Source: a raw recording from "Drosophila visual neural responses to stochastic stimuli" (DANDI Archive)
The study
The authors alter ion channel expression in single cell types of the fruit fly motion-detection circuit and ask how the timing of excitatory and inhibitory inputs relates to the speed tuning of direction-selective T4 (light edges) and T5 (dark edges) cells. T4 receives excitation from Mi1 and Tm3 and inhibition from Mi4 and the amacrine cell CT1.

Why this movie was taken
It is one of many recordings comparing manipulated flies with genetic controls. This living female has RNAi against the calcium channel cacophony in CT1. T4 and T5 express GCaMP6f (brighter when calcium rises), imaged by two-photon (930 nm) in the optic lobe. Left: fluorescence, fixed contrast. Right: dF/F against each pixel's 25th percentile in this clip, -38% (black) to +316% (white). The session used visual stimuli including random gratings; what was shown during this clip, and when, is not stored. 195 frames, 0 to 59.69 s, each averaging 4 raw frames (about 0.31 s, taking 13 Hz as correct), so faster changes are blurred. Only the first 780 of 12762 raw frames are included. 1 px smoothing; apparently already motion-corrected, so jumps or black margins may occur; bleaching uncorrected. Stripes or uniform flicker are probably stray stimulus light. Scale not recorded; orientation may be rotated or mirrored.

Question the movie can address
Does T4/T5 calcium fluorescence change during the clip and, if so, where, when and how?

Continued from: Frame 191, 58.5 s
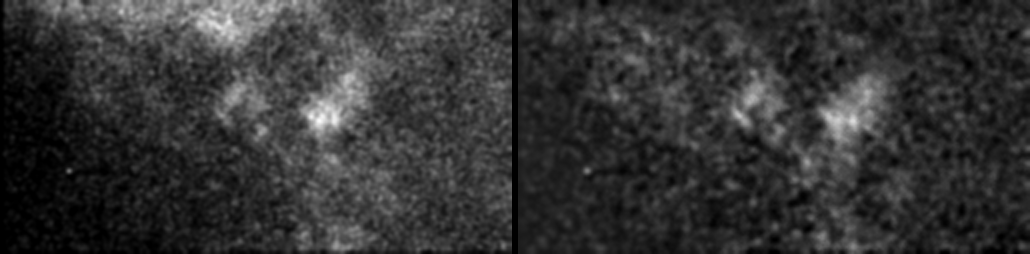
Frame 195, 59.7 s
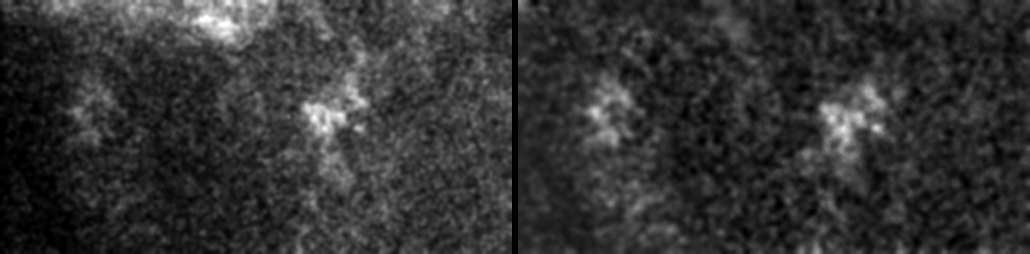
T4/T5 activity repeats the opening of the first light-edge response: a deep cluster fires, then a distant group in the sparse zone. The border group fades by 58.8 s as the deep cluster strengthens in place. At 59.1 s its puncta reach the top of the dF/F scale and a short extension toward the lower margin fills with calcium, probably part of the same arbor or a neighbour's. It then dims but remains active. The neurite band's bright spot also sharpens at 59.1 s, so a focus change may exaggerate this peak.

Far out in the sparsely labelled zone, calcium is barely up at 59.4 s and by 59.7 s fills a loose ring of puncta, with haze toward the lower margin. The rise also shows in raw fluorescence, so low baseline alone does not create it. The same two groups were active together at 11.1 s, about 48.6 s earlier, when stray light was rising in the same way and the first inward sweep was starting.

Such a repeat is strong evidence that these T4 processes answer the stimulus rather than fire at random. The distant group is probably a light edge entering again, and the clip ends before it travels. Control clips also restart responding at about 57 s, so the CT1 knockdown is not needed for it.

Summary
T4 and T5 compute motion direction by comparing inputs from neighbouring points in visual space. In T4, Mi1 and Tm3 excite while Mi4 and CT1 inhibit; CT1 also inhibits T5 (PMC6338461). Here CT1 has reduced cacophony, probably weakening its release. GCaMP6f reports the resulting calcium in T4/T5 processes.

After a weak rise in the first second, the processes were quiet until about 8.6 s. Four sweeps then crossed the map, each lasting one to two seconds: inward at 11 to 13 s, inward at 22.8 to 24.6 s, outward at 34.2 to 36.0 s and outward at 46.5 to 47.7 s. Stray light in the tissue-free margin rose during the first and third and fell during the second and fourth. These are therefore probably a light edge and a dark edge in one direction, then both in the opposite direction, driving T4, T5, T4 and T5. Between sweeps, activity stayed at fixed sites on the bright plateaus (15 to 23 s and 37 to 46 s), and spread slowly on the dim screen (25.5 to 33 s). All was quiet at 53 to 56.6 s. From 57.2 s light and activity began to repeat the opening, about 48 s later.

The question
T4/T5 calcium fluorescence clearly changes: local groups rise from grain to the top of the dF/F scale within 0.3 to 0.6 s, and responses at the sweeps halve in about 0.6 s. Fixed sites can stay active for several seconds. The field-wide dF/F rise of about 30% on the bright plateaus is stray light, not calcium. The movie shows where, when and how clearly, and stray light gives much of the why, although the stimulus itself was not recorded. Single clips from three control flies respond on the same schedule, and both CT1-driver controls show the same order of directions. Their light-sweep peaks (226 to 336% dF/F above the field median, against 216 and 256% here) and decays (0.3 to 0.6 s) show no gross difference in the expected direction. One clip per fly, with different focal planes, cannot rule out a subtler effect of the CT1 knockdown on strength or speed tuning.

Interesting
1. Columns were excited in both directions at about a quarter of the field's width per second, once with rising and once with falling light each way. T4 and T5 subtypes of opposite preference probably took turns. I am confident of the travel and stimulus locking, moderately sure of T4 versus T5, and unsure of subtypes. Test: align to the stimulus file and map each site's polarity and direction tuning.

2. A patch in the sparse zone was active in every frame from 38.5 to about 43 s under steady light, and two other sites fired on both bright plateaus. This could be tonic drive by luminance, repeated drive by a hidden pattern, or spontaneous firing. Controls also show fixed sites, so a knockdown effect is doubtful. Test: steady screens of different brightness in knockdown and control flies.

3. Active processes formed rings at 25.5, 34.2, 57.5 and 59.7 s, clearest at 25.8 and 57.5 s. They may surround an unlabelled neurite, perhaps a CT1 terminal or another input, or a soma's dark nucleus; the rings are clear, their identity a guess. Test: label CT1 in a second colour, with higher-resolution stacks or electron microscopy.

